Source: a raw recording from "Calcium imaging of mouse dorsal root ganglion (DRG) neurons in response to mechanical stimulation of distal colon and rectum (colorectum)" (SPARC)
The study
The authors keep mouse colorectum, spinal nerves and DRGs (T12 to S1) connected ex vivo in 32–34°C Krebs solution, stimulate the colorectum mechanically, then chemically, and map which DRG neurons respond.

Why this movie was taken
It is one of many recordings made to characterise colorectal sensory neurons across ganglia. This is the L1 DRG of a male mouse, 14.5 weeks, saline group. The stimulus, inferred from the file name, is probably graded colorectal distension (15 to 60 mmHg); onset times are not recorded. VGLUT2 sensory neurons express GCaMP6f (brighter when calcium rises); only a small share of them serve the colon. Widefield. Top: fluorescence as deposited, reduced in size. Bottom: the same field, aligned, showing each spot's rise over baseline relative to its surroundings (black none, white 8%), lightly smoothed. It hides field-wide changes; focus shifts, movement or debris can light it up, and rings or crescents are probably dust. 172 frames cover 0 to 39.9 s, about 0.23 s apart; one frame in 14 was kept, so brief events can be missed. Scale not recorded.

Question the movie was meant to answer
Do any neurons in this ganglion change calcium during the recording and, if so, which, when and for how long?

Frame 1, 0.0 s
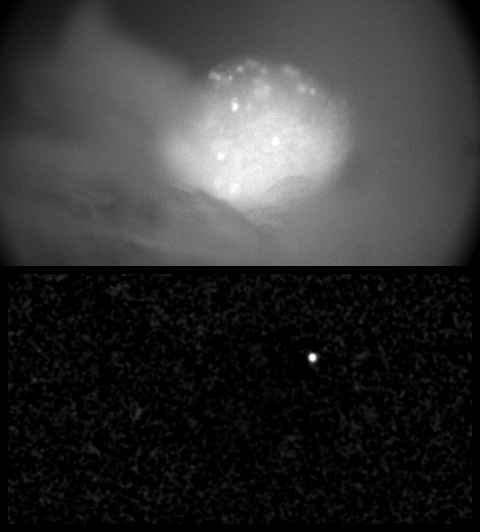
This L1 dorsal root ganglion holds the cell bodies of sensory neurons whose peripheral axons run out through the spinal nerve; only a few are expected to end in the colorectum. Stretch of the gut wall opens mechanically gated channels in those endings, and action potentials travel toward the spinal cord. When spikes invade the soma, voltage-gated calcium channels open and calcium binds GCaMP6f, so brightness follows recent firing with a lag of tenths of a second. The recording, probably made during graded distension, asks which somata do this and for how long.

One neuron near the ganglion's edge, on the side away from the tissue overlying its base, already has raised calcium: a compact, soma-like spot saturates the rise map and coincides with a small bright cell in the raw image. Its onset precedes the movie, so it may be firing spontaneously, responding to a stimulus already under way, or decaying from earlier activity. The other bright somata, along that same margin and across the ganglion, show no rise, so their brightness probably reflects strong GCaMP expression or steadily high calcium, as in a damaged cell. The diffuse glow is probably out-of-focus somata and tissue autofluorescence. The rest of the visible population is at baseline.

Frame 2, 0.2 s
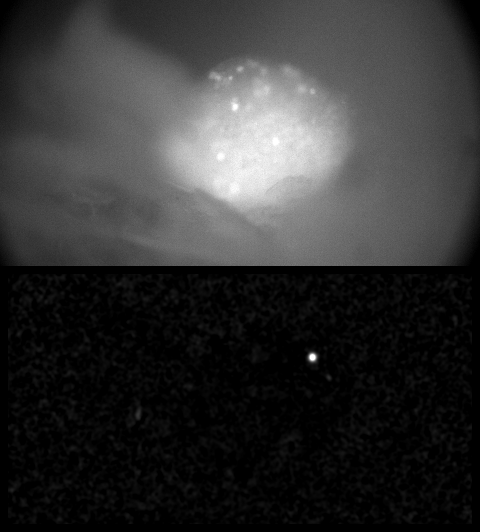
The active neuron at the ganglion's edge keeps its calcium high: its spot still saturates the rise map, with no clear change in extent. GCaMP6f usually loses much of a single-spike signal within a few tenths of a second, though large calcium loads in sensory somata clear more slowly. The soma may therefore still be receiving spikes, or may be slowly exporting calcium from an earlier burst. Because the map clips at 8%, a modest rise or fall above that level would be hidden.

A very faint patch appears close to this neuron, just inside the same margin. It could be the start of calcium entry in a second soma, but it is barely above the flicker, so one frame does not establish a response. Another faint, elongated streak lies off the ganglion over the adjoining tissue, where no soma is evident, and is more likely movement or debris. The other visible neurons stay at baseline.

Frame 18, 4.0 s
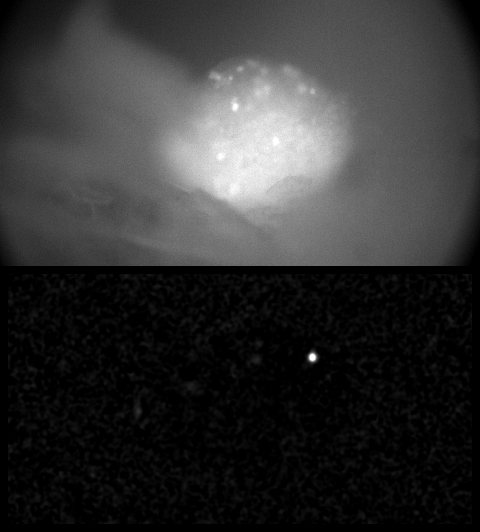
The marginal neuron keeps its calcium high for the whole interval, so the observed elevation reaches at least 4 s. The rise map is clipped, but in the raw image the soma stands about 17% above its baseline at the start, climbs to about 20% near 2 s and stays close to that. That is too long for GCaMP6f's response to a single spike. In mouse DRG somata GCaMP6f separates individual spikes up to about 4 Hz, and at 8 Hz they merge into a raised level (PMC6513768), so a plateau that is still rising fits a fast, continuing spike train better than slow clearance of one earlier load. A slowly adapting stretch-sensitive afferent could fire this way during held distension, but so could a spontaneously active or injured neuron, and without a stimulus time these cannot be separated.

The faint patch beside it fades over about a second, so it is at most a small calcium rise in a second soma and not yet a sustained response. Another compact spot, between two bright neurons deep in the ganglion, reaches only 1 to 2% near 0.9 s and weakly again near 2.8 s; a few spikes there are possible. The streak over the adjoining tissue stays put as a thin crescent, so it is probably dust or an edge artefact. No second soma has been convincingly recruited.

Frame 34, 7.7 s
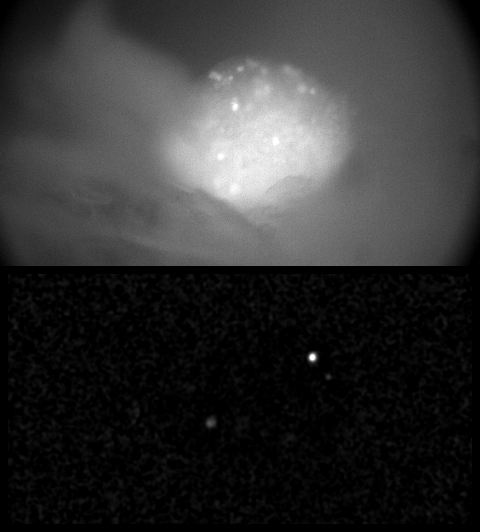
Two further neurons now take up calcium. In the part of the ganglion toward the overlying tissue, a compact, stationary spot emerges between 4.4 and 5.4 s, reaches about 3.5% by 6.3 s and then holds. It lies about a soma's width from a bright neuron that does not itself brighten, so it is a separate, dimmer cell; call it the basal neuron. A ramp over one to two seconds to a plateau suggests a spike train building calcium in the soma. A second spot, close to the marginal neuron, climbs over the same seconds to 3 to 4% by 6.5 s.

Their near-simultaneous onsets could reflect a shared stimulus, such as a pressure step, or a chance overlap of spontaneous bursts. Focus or movement is a weak explanation: the ganglion shifts by a tiny fraction of a soma, the bright neurons stay level and neither spot has a dark twin. The basal cell's site also lights up as a soma in a second recording of this ganglion. A broader, weaker patch on the nerve side, about 1% from 4.7 s, dips at 6.5 s and returns near 7.2 s; it could be a neuron below the focal plane.

The marginal neuron's calcium starts to sag, from about 18% to about 16% above baseline, which fits slow adaptation of its firing.

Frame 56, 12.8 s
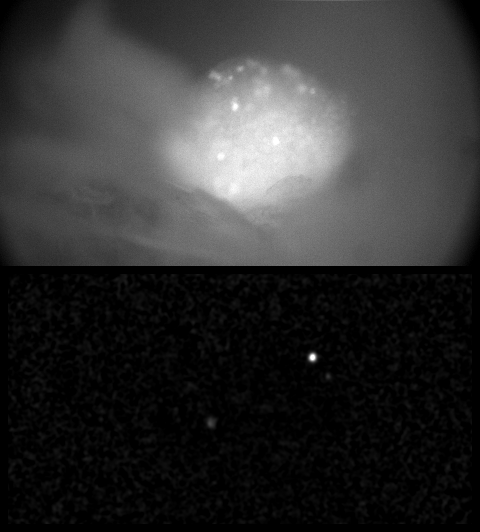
The marginal neuron's calcium keeps sagging slowly while staying above the map's ceiling. In the raw image it declines from about 16% above baseline near 8 s to about 14% by 12.8 s, and its clipped core shrinks with it. Its elevation now spans at least 12.8 s. A slow slide like this fits an afferent that is still firing but adapting, with calcium entry gradually losing ground to extrusion, although slow bleaching of the indicator could add a little.

The basal neuron and the marginal neuron's neighbour fade and return together. The basal cell falls from about 3.7% to under 2% by 8.9 s, then climbs to a larger peak of about 5% at 11.7 s and eases to about 3% by 12.8 s. The neighbour sinks to about 1% by 8.4 s and is back near 4% from 10.3 to 12.6 s. Two compact somata far apart in the ganglion brighten without any dark twin, and the bright neurons beside them stay level, so both are probably real responses. A shared waxing and waning drive, such as a colonic contraction or a change in pressure, would explain the matching time course, but coincident bursts cannot be excluded. Weak disturbances of the bright marginal cluster near 9 s, and of the nerve-side edge near 10.5 s, come from movement and are too small to account for changes of this size.

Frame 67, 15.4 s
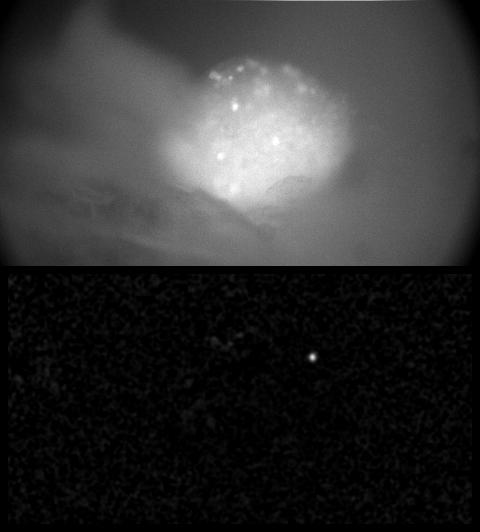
The marginal neuron's long plateau begins to give way. It slides to about 13% above baseline by 14.9 s, then drops to about 9% at 15.4 s, after a calcium signal that has lasted about 15 s. Its drive has probably weakened, so that extrusion now outpaces calcium entry.

The other two responders decline as well. The marginal neuron's neighbour loses its signal first, from about 2% at 12.8 s to around 1% or less from 13.3 s. The basal neuron decays gradually from about 3% to 2% by 14.7 s and reaches about 1% at 15.4 s, in the same half second as the marginal neuron's drop. Loss of a shared stimulus could end both, though each may simply have adapted.

A slight movement or focus change also occurs at 15.4 s: faint mottling appears over the bright marginal cluster and the adjoining tissue, and the cluster becomes slightly sharper. Colonic contraction or a pressure change could tug on the attached nerve, but so could bath motion. Sharper focus would not be expected to dim a soma along the same margin, so movement alone is a poor explanation for the falls. A small compact spot of 2 to 3% near a second bright neuron, around 13.3 to 14.5 s, may be a brief response in another soma, but it is seen only briefly.

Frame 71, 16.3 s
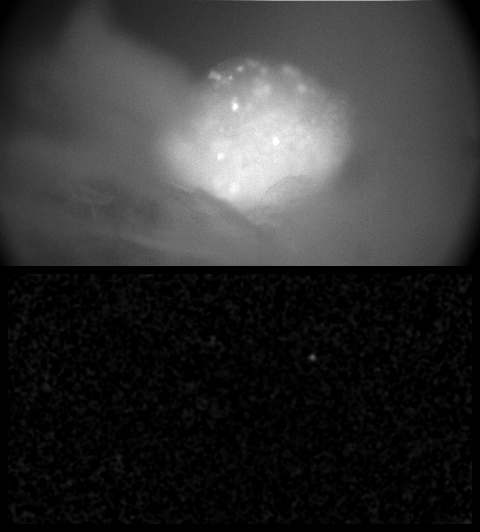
The marginal neuron's calcium is now falling steadily. Its raw signal drops from about 9% above baseline at 15.4 s to about 4% at 16.3 s, while the spot stays in place. A bright soma immediately beside it along the margin does not change, so a focus change is an unlikely cause, even though motion-related mottling over the bright cluster peaks near 15.6 to 15.9 s.

Losing about half the signal in under a second fits calcium leaving GCaMP6f as membrane pumps and internal stores clear the soma. Clearance this fast could hardly have left 15 s of elevation from one earlier load, so calcium entry, probably through repeated spiking, likely sustained the signal and has now stopped or slowed. Stimulus release, adaptation or the end of a spontaneous burst could explain this. The basal neuron settles to about 1% above its baseline over the same second, so both sustained responses have all but ended together, as the end of a shared stimulus would predict. No other soma starts to respond.

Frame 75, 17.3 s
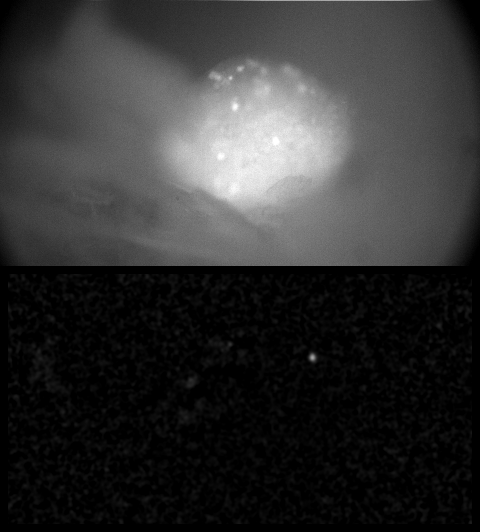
The marginal neuron fires again. Its signal climbs from about 3.5% above baseline at 16.6 s to about 10% at 17.0 s, then eases to about 7% at 17.3 s; the smoothed rise map blunts this peak. The spot remains compact and in place. A rebound within half a second fits a new train of spikes reopening somatic calcium channels. A colonic afferent could do this if wall tension fluctuated, but so could a spontaneously bursting cell.

The ganglion is jolted at the same time. The bright marginal cluster blurs and resharpens between 16.8 and 17.3 s, and broad, weak patches appear near the nerve-side edge. Those patches are too diffuse to count as newly recruited neurons. Movement is nevertheless a poor explanation for the rebound, because the bright soma immediately beside this neuron stays level through the jolt, and a shift of a small fraction of a soma could not more than double the signal of such a dim cell. The jolt and the spikes may instead share a cause, such as a contraction or pressure change that tugs the nerve and also stretches the ending.

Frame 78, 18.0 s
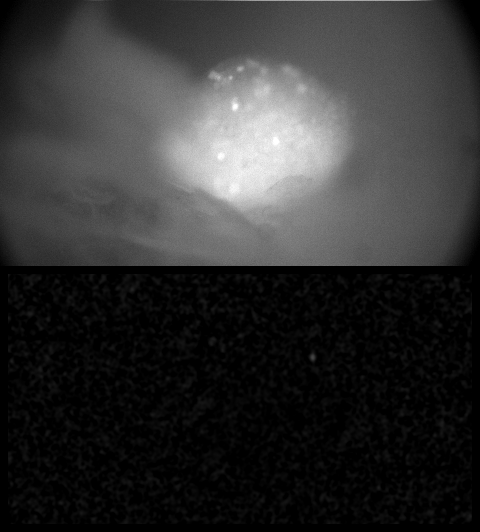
The marginal neuron's calcium falls again, and the rebound proves brief. Its raw signal drops at each sampled moment, from about 7% above baseline at 17.3 s to about 3% at 18.0 s, while the spot stays in place. Losing more than half the signal in 0.7 s fits a short spike train that ended, after which membrane pumps and internal stores cleared calcium and GCaMP6f released it.

The diffuse patches near the nerve-side edge are almost gone by 17.7 s, yet the neuron keeps dimming to 18.0 s, and the bright soma beside it does not change. The fall is therefore this cell's own clearance rather than a loss of focus. The neuron remains slightly elevated, and no other soma shows a convincing response.

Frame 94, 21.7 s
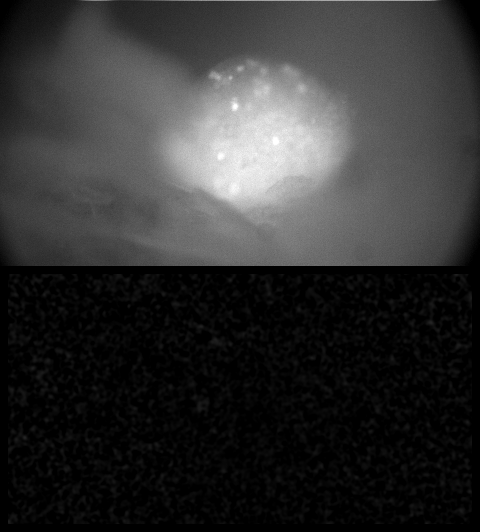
The marginal neuron's calcium now approaches baseline through a series of separate short transients. It jumps to about 5% at 18.4 s, decays to about 1% by 20.1 s, rises to about 4% at 20.3 s and 6% at 20.8 s, and is back near 1% by 21.7 s. Each rise takes one or two samples and each fall about a second. The sustained phase is over, and this pattern fits sparse spikes or short bursts, each letting in a little calcium that is then cleared. An afferent whose stimulus has been released or to which it has adapted could do this, as could a cell with irregular spontaneous firing.

A broad patch on the nerve side builds to about 1.5% around 19.8 s, when the marginal neuron is nearly silent, and fades by about 21 s. It has no sharp soma outline, but it is a rounded rise without a dark twin, and the same site brightens as a soma-like spot for several seconds in a second recording of this ganglion. It is possibly a neuron below the focal plane taking up calcium for a second or two.

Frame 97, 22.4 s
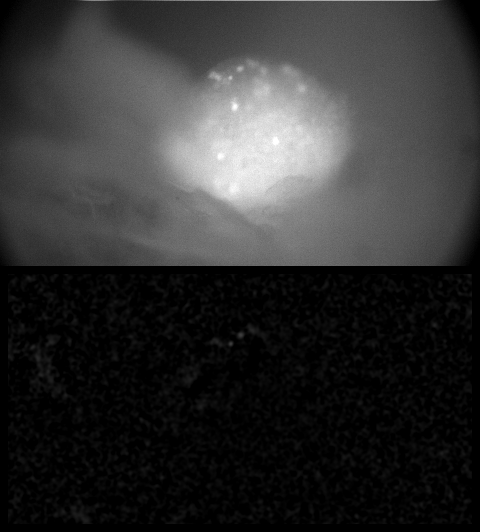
The ganglion and its attached tissue have probably shifted slightly or changed focus, and no new neuron is convincingly firing. From 21.9 s, several already bright somata along the ganglion's margin lift together. Two compact spots and fainter patches beside them strengthen by 22.2 s and hold at 22.4 s, reaching only about 2%. A shared spike volley from a pressure step could raise calcium in neighbouring afferents this way. However, weak patches rise over the same half second at the nerve-side edge and in adjoining tissue well outside the ganglion, where no somata are evident and spiking would not be expected to produce a GCaMP signal from cell bodies.

This resembles the mottling at 15.4 s, so a tug from colonic contraction, a distension change or bath motion is more likely than recruitment. No soma approaches the earlier sustained rise, so the long response has not resumed. A small calcium rise within the marginal group cannot be excluded.

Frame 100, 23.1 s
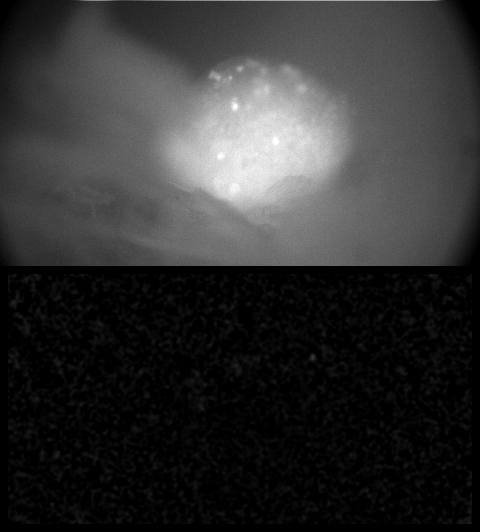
The marginal neuron shows a small, fresh calcium rise just after the movement-like disturbance ends. It is silent at 22.6 s, jumps to between 4 and 5% above baseline at 22.9 s and has already fallen to about 2.5% by 23.1 s. The spot coincides with the soma that carried the long response, so it is the same cell. A rise within one sample and a fall over the next few tenths of a second fit one or a few spikes admitting calcium, as in the separate transients between 18 and 21 s, and the rise is far below the earlier sustained elevation. Spontaneous firing or weak residual drive could cause it.

The marginal cluster and the patches outside the ganglion fade together by 22.6 s and are nearly gone by 22.9 s. This shared reversal strengthens the reading of tissue or focus shift over recruitment. The neuron's rise comes as those signals vanish, and the bright soma beside it stays level, so the same movement is an unlikely cause.

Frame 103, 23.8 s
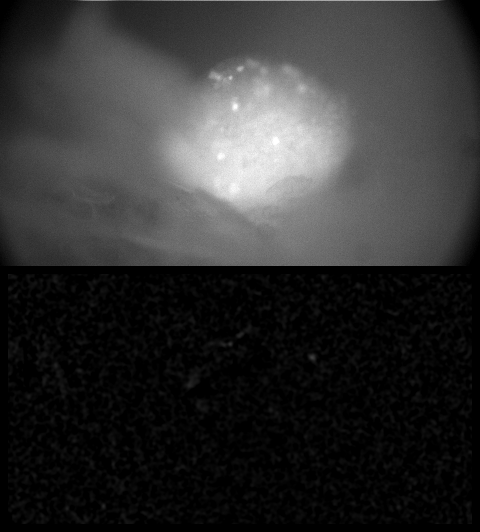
The marginal neuron produces another brief calcium rise rather than one that keeps building. Its signal decays to about 1% by 23.6 s and returns to about 4% at 23.8 s. A compact rise recurring in the same soma within a second fits isolated spikes or short bursts, each admitting a small calcium load that the cell soon clears. Weak residual drive from its ending or spontaneous firing could produce this, and nothing suggests that the sustained response is resuming.

The ganglion is jolted during the same second. At 23.3 s, patches appear at the nerve-side edge and within the ganglion while an area of distant adjoining tissue darkens, and the bright marginal cluster blurs. By 23.8 s, a thin streak follows that cluster, as displaced soma edges would. The tissue has probably been tugged by the gut or bath, so neither the patches nor the streak establishes a newly active neuron. The jolt does not explain the marginal neuron's rise, because the bright soma beside it stays level and the jolt is strongest at 23.3 s, when the neuron's signal is falling.

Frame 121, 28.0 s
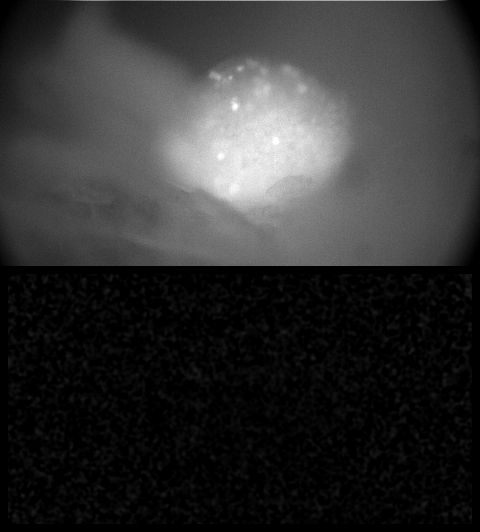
The marginal neuron falls silent and then produces one brief, isolated calcium rise. Its signal declines from about 4% at 23.8 s, lingers at 1 to 2% until about 25.2 s, and then rests at baseline to 26.8 s. It jumps to about 6% at 27.3 s and has fallen to about 1.5% by 28.0 s; the smoothed rise map shows this as roughly 3%. The timing fits one spike or a short burst opening somatic calcium channels, followed by clearance in under a second.

The movement-like streak along the marginal cluster fades by 25.2 s, and no comparable disturbance accompanies the 27.3 s rise. That makes it the cleanest late transient in this soma, and it supports reading the similar rises near 23 s as firing. Sparse spontaneous firing or weak residual drive after a stimulus could each explain it. No other soma responds, and the sustained phase has not resumed.

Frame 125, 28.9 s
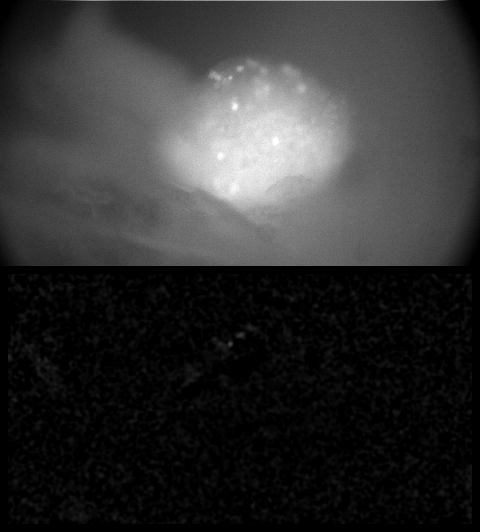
The ganglion and its attached tissue are probably being displaced or defocused again, with no convincing new firing. From 28.2 s, several already bright somata in the marginal cluster lift together with a patch at the nerve-side edge. They strengthen by 28.5 to 28.7 s and hold near 2% at 28.9 s. Darker areas lie directly beside both, as expected when bright structures shift over dimmer tissue, and by 28.7 s a streak appears in adjoining tissue far from any visible soma. A shared spike volley would not explain that pattern, though a small calcium rise hidden within the cluster cannot be excluded.

Similar disturbances peaked near 9.1, 15.6 and 22.2 s, so they recur about every 6.5 s, and sharper jolts followed each by about 1.5 s. A slow rhythm such as colonic contraction could tug the nerve this regularly, but stepped changes in colonic pressure or a periodic bath flow could too.

The marginal neuron's last trace at 28.0 s fades by 28.5 s and does not return by 28.9 s, so its transient near 27.3 s peaked well before this movement built up.

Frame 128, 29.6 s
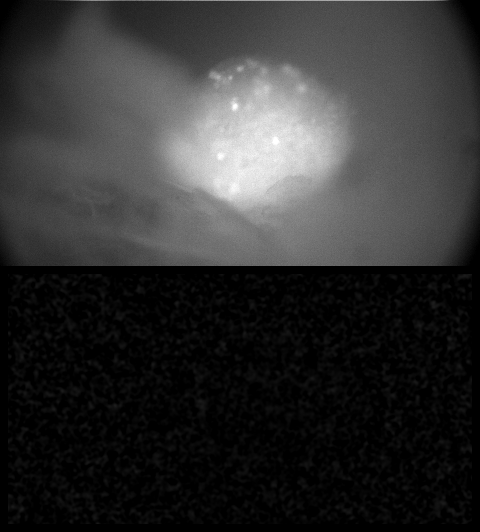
The ganglion and its attached tissue probably settle back, and its visible neurons rest at baseline. The rise over the marginal somata is already weak by 29.2 s and lost in the flicker by 29.4 s, together with the nerve-side patch, its dark neighbour and the streak in distant tissue. GCaMP6f in a soma could dim this fast after a few spikes, but tissue without visible cell bodies should not follow the same time course. The shared reversal therefore strengthens the reading of a brief tug or focus change. Its cause, whether gut contraction, pressure change or bath flow, remains unknown.

The marginal neuron stays silent through 29.6 s, with no detectable calcium signal since its trace at 28.0 s. This fits an afferent that is undriven or adapted, or a spontaneous cell between spikes. A faint smudge inside the nerve-side part of the ganglion at 29.4 s barely exceeds flicker and is weaker by 29.6 s, so it does not establish another active neuron.

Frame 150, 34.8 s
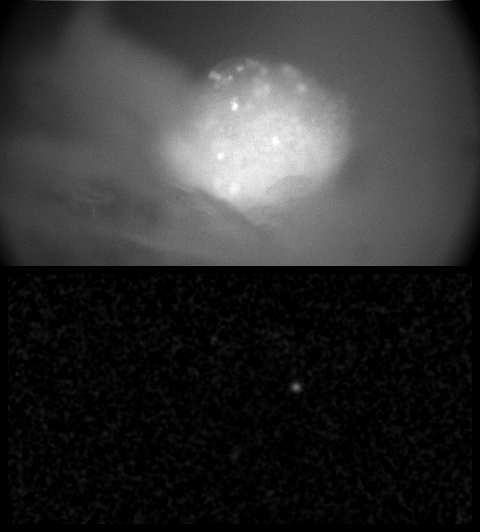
Another sensory neuron now takes up calcium and keeps the level raised. Its soma is silent through 31.5 s, edges up at 31.7 s, jumps to about 3.5% by 32.2 s and holds at about 3 to 5% to 34.8 s. It lies inside the ganglion, between a bright interior neuron and the outer margin, so it is not the marginal cell, its neighbour or the basal cell that responded earlier. Its dim raw fluorescence suggests low GCaMP expression or depth.

A rise within about half a second, then more than 2 s of plateau, fits repeated spiking with calcium entry balancing clearance. The spot stays in place without mottling or streaks elsewhere, so tissue movement is a weak explanation. The same soma also responds for several seconds in a second recording of this ganglion, made probably during fluid flow along the colorectal lining. That would fit an afferent sensitive to both stretch and flow (a muscular-mucosal type, PMC6513768), but without stimulus times recurrent spontaneous bursting fits as well.

The marginal neuron is almost quiet, with one small rise of about 2% from 30.8 to 31.5 s that fits a stray spike or two. A signal within the bright marginal cluster begins to creep up from about 33.8 s and is still too small to interpret.

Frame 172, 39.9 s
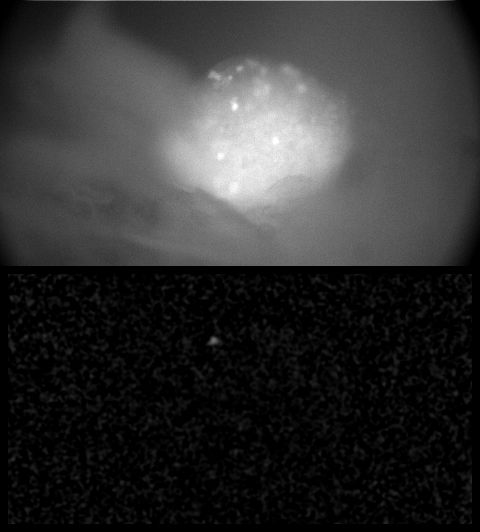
The interior neuron ends its response: its calcium slides from about 4% at 34.8 s to under 2% by 35.7 s, lingers weakly to 36.4 s and is undetectable by 37.3 s. The smooth fall over about a second suggests that spiking stopped and the soma cleared its calcium, giving an elevation of about 4 to 5 s. Stimulus release, adaptation or a finished spontaneous burst could each explain this.

As it fades, a weaker compact spot deeper in the ganglion, between two bright neurons, rises from 35.5 s to about 2% near 36.5 s and declines to about 1% by 39 s. The same site flickered near 0.9 s, and in a second recording of this ganglion it lights up strongly as a soma, so this is probably another neuron responding weakly.

A signal within the bright marginal cluster climbs slowly to between 4 and 5% by 38.7 s and persists at 39.9 s. Its total brightness grows while its position stays put, so a simple sideways shift is not the cause, and a neuron there may be accumulating calcium through repeated firing. However, the climb runs in step with a slow drift of the ganglion, so gradual refocusing of an already bright soma is not excluded and recruitment is only possible. The recording ends before any recovery.

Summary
Stretch-sensitive endings in the gut wall send spikes past DRG somata. Spikes that invade a soma open calcium channels, and GCaMP6f brightens until pumps and internal stores clear the calcium. In this L1 ganglion, one small marginal neuron was already elevated at 0 s, peaked at about 20% above baseline near 2 s, slid to about 13% by 14.9 s and fell to about 4% by 16.3 s, probably as repeated firing adapted and then stopped. Separate short transients followed near 17.0 (10%), 18.4, 20.3, 20.8, 22.9, 23.8 and 27.3 s, with a faint one at 31 s. A basal neuron and a neighbour of the marginal cell rose together from about 5 s, dipped near 8.5 to 9 s, peaked again at 4 to 5% near 12 s and ended by about 15.5 and 13.5 s. A dim interior neuron rose at 32 s, held 3 to 5% to 34.8 s and was undetectable by 37.3 s. Weaker signals, one deeper in the ganglion from 35.5 s, one on the nerve side near 5 and 19.8 s, and one climbing in the bright marginal cluster from about 34 s, are less certain. Tissue or focus shifts recurring about every 6.5 s produced other apparent rises. Most visible neurons showed no convincing response.

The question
Yes. The marginal neuron clearly changed calcium: at least 15 s of high signal from before 0 s, then brief transients to 27.3 s (compare 0.0, 12.8 and 21.7 s; its small bright soma disappears from the raw image). The interior neuron clearly responded from about 32 to 37 s (best at 33.1 to 34.8 s). The basal neuron (about 5 to 15.5 s) and the marginal neighbour (about 5 to 13.5 s) very probably responded (best near 7 and 12 s): each is compact, stays put and changes while the bright neurons stay level. The basal and interior sites also light up, at other times, in a second recording of this ganglion. The deeper spot at 35.5 to 39 s is probable but weak; the nerve-side patch and the cluster signal are only possible. The movie answers partly: the first cell's onset is missing, and no response can be tied to distension.

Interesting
1. The marginal neuron went from a slowly sagging, sustained signal to sparse, brief rises. This could be slow adaptation, after-discharge following stimulus release, or irregular spontaneous firing. I am confident of the change, not its cause. Synchronised pressure records, repeated steps, and silencing the peripheral nerve with lidocaine would separate these.

2. The basal neuron and the marginal neighbour waxed and waned together, and the basal and marginal signals fell in the same second near 15.4 s, while the interior neuron fired only later. In the second recording, probably during mucosal flow, the basal and interior somata responded nearly together and the marginal one stayed silent. Shared drive with different thresholds or stimulus preferences would explain this, for example cells sensitive to both stretch and flow beside a cell sensitive to stretch alone, but so would independent spontaneous bursts. Confidence is good for the responses and low for their meaning. Repeating each stimulus with logged times, and retrograde tracing from the colon wall, would test this.

3. Movement-like disturbances peaked near 9.1, 15.6, 22.2 and 28.7 s, and the first three were each followed about 1.5 s later by a sharper jolt. This rhythm was absent from the second recording of the same ganglion. Gut contractions may tug the ganglion through its nerve, or the disturbances may mark pressure steps, since related experiments used four brief distension steps (PMC6513768); bath flow could also do it. I am confident of the rhythm, not its source. Longer recordings with colonic pressure, repeated with perfusion paused and with nifedipine on the colon alone, would test it.

